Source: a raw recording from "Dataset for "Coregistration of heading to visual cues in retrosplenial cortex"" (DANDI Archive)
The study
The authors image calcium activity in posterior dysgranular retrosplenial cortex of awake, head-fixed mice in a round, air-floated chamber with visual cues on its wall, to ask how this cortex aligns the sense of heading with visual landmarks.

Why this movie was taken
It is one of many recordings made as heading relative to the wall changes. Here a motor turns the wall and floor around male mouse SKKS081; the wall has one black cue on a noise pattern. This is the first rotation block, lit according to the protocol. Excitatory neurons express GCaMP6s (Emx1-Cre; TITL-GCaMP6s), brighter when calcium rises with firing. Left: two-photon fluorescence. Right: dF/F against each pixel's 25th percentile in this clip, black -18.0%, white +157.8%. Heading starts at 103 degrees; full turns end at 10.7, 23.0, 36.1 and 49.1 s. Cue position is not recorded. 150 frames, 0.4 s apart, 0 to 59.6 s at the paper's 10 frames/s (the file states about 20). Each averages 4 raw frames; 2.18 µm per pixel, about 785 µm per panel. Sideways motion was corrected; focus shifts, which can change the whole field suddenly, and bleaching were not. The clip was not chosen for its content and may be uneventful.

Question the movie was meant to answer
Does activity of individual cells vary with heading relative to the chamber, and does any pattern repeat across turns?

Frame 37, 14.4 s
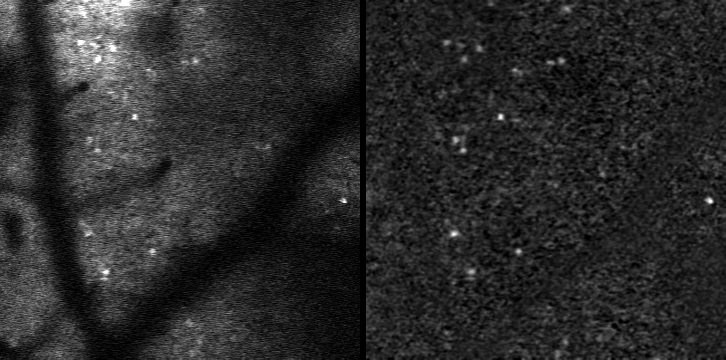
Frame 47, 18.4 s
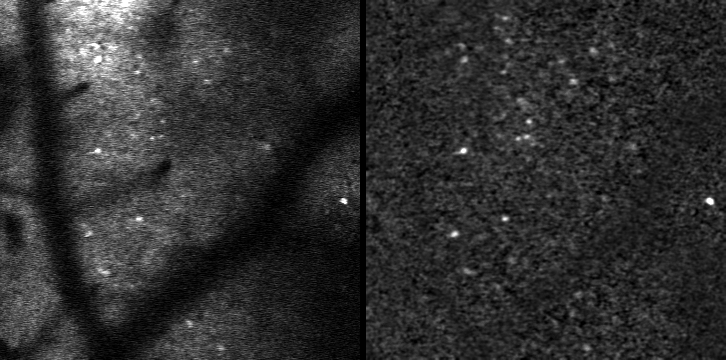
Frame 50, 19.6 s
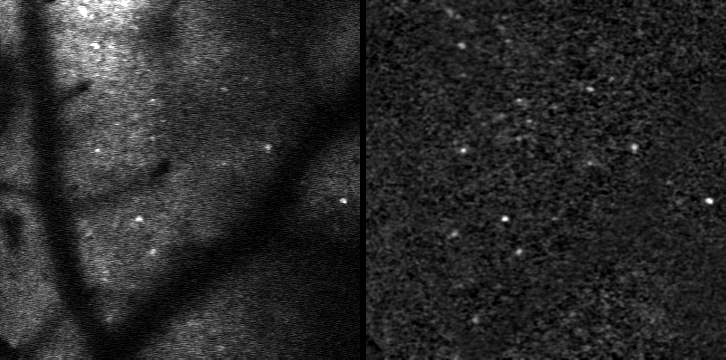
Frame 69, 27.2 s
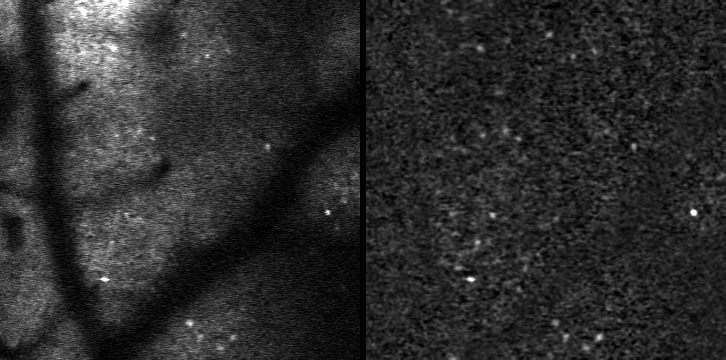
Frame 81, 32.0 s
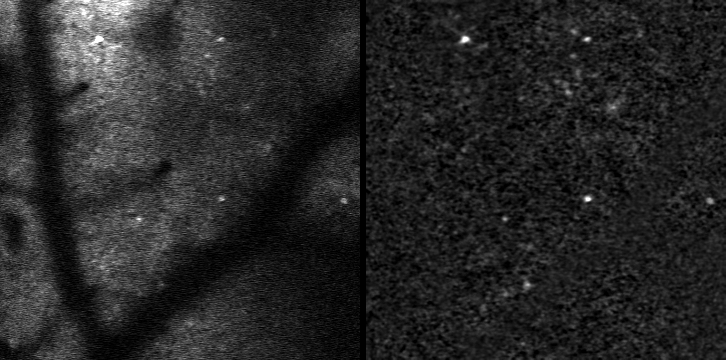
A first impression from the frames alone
A group of cells lights together near 30 to 65 degrees in turns one, two and five but largely skips turns three and four. The frames show overlapping sets of cells bright at 8.8 to 10.0 s, 20.4 to 22.0 s and 58.8 to 59.6 s, all near the same wall heading, while few of them light at that heading in turns three and four. Head-direction and landmark-related firing is known in this cortex. I infer that the wall view selects the group and that behavioural state or adaptation decides whether it fires on a given pass. This goes beyond single-cell tuning, because the group appears to fail and return together. In turn five it coincides with a field-wide rise, so shared drive alone is a rival explanation.

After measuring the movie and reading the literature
Heading cells recur; joint skipping remains unproven
In one mouse watching its chamber turn, some retrosplenial neurons prefer the same wall heading in two recordings of one field, but whether they skip turns three and four together is undecided, because the signal for it rests on very few cells.

Tests that could not be run come first: pupil, running, darkness, moved cues and more turns are not available, so no cause of the claimed failure is tested.

The first reader saw a group of cells near 30-65 degrees that light on turns one, two and five and skip three and four. Overlap at that heading is real, in mostly compact spots without measurable large motion or defocus. It is thin: 70 of 95 active regions fire on one pass, only 1 of 353 on all of one, two and five, and 15 fit the looser description, against 12.4 with totals held fixed (p=0.13). Turn four shares five of its twelve cells with turn one.

Heading preference is the secure part. 41 of 353 cells pass a tuning test (17.7 expected), and the population effect survives removal of the start and end of the clip. A second recording shows the same field. Of 19 cells tuned to this heading there, 12 prefer it here, against 87 of 477 others. Elsewhere support is uneven: in three of five other movies the tuned count is at chance.

Joint failure is undecided. The 19 independently chosen cells are active 5, 3, 2, 1, 6. Turns three and four are their lowest pair of ten, which favours the reader (p=0.024 against independence and 0.055 against matched cells, allowing for the choice of pair). Both directions of cross-selection together argue against full independence (p=0.023), but neither exceeds amplitude-matched cells (p=0.16, 0.11). Without two cells that helped define the pattern, the contrast falls to 0.51 (p=0.09 and 0.32), though removing them is itself biased. Only 10 of the 19 responded at all, so partial gating would usually be missed; my earlier statement of high power was too strong. Several of the cells miss different turns in the second recording. Passes three and four were also the slowest.

I therefore favour real but unreliable heading cells with partly shared variation, and leave a dedicated gated group at about one in four or five. The excerpt's five passes, onset surge and clipped last pass, together with post hoc choice of heading and turns, could have made the pattern look sharper.

That cells repeat at a heading is in the source paper; I found no joint-failure analysis in the passages read. Nearest relatives are thalamic network gain (PMC10060160), fast response reduction and locomotion dependence in retrosplenial cortex (PMC7438634) and state-dependent repeat similarity in V1 (PMC9481246).

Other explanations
1. A heading group that fails jointly (about 25%). For: the directional contrast and combined p above; selection within this movie gives 7, 7, 1, 1, 9 of 17, variance ratio 5.3, above other cells (p=0.019), though circular. Against: the effect vanishes without two cells; only one cell fires on all three; in rec_16005617 several cells miss different turns (y215,x163 fires on 3 and 4; y219,x192 mainly on 2 and 3; y14,x59 on 1, 2, 3, 5).

2. Field-wide drive as the full account (about 5%). For: activity falls over turns at many headings and rises at 58.8 s. Against: with the other cells regressed out, cells seeded on pass 5 still rise on passes 1 and 2 (z 2.6, 2.9) and pass-2 cells on pass 5 (2.1). Contrary detail: pass-1 cells do not recur on pass 5 (0.55), and passes 3 and 4 share cells too (2.0 for cells seeded on 3, but 0.33 for those seeded on 4).

3. Turn speed. Passes 3 and 4 are the slowest (32, 29, 22, 25, 29 deg/s). Confounded; cannot be separated with five passes.

4. Shifted preference on turns 3-4: no displaced peak found. Unlikely.

5. Axial shift locked to the motor: no large change seen; small shifts not excluded. Unlikely, since tuning repeats across recordings.

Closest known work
PMC10082791 (opened in part): nearest; same data. Same: cells repeating at a heading across turns. Differs: trial-averaged, no joint failure in passages read.

PMC10060160 (opened by passages): anterodorsal thalamic head-direction cells; activity varies along a second dimension, 'network gain', especially with cue conflict. Same: cells rise and fall together. Differs: thalamus, network-wide, cue manipulation.

PMC7438634 (opened by passages): mouse retrosplenial visual responses reduce more than V1's within a session (0.35 vs 0.11) and depend on locomotion. Same: area, response loss over repeats. Differs: displayed stimuli, no heading group.

PMC9481246 (opened by passages): behavioural state changes similarity of V1 responses to repeats. Differs: V1, Neuropixels.

PMC5557927, PMC10932540: search abstracts only.

Left as new, if true: joint failure confined to cells sharing one heading in retrosplenial cortex.

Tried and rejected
Variance ratios for groups defined within the same movie: circular.

My own first reading that strong gating would surely have been seen: withdrawn after simulations at the true responsiveness.

My first comparison with 'other active cells' (p=0.31): replaced, because the others were selected for activity; amplitude matching gives 0.16.

Window Dice overlap shows little heading effect (0.065 vs 0.056), so tuning is modest.

A check ran out of memory; rerun as 28.

Could processing have made this? Four-frame averaging and slow GCaMP6s blur heading by tens of degrees but cannot select turns. The excerpt matters: it holds 600 of 1950 raw frames, five passes, starts with a surge and cuts pass 5 at the frame end; choosing this heading and these turns post hoc could produce the pattern. Projections were not used for traces, but ROI choice favours active cells.

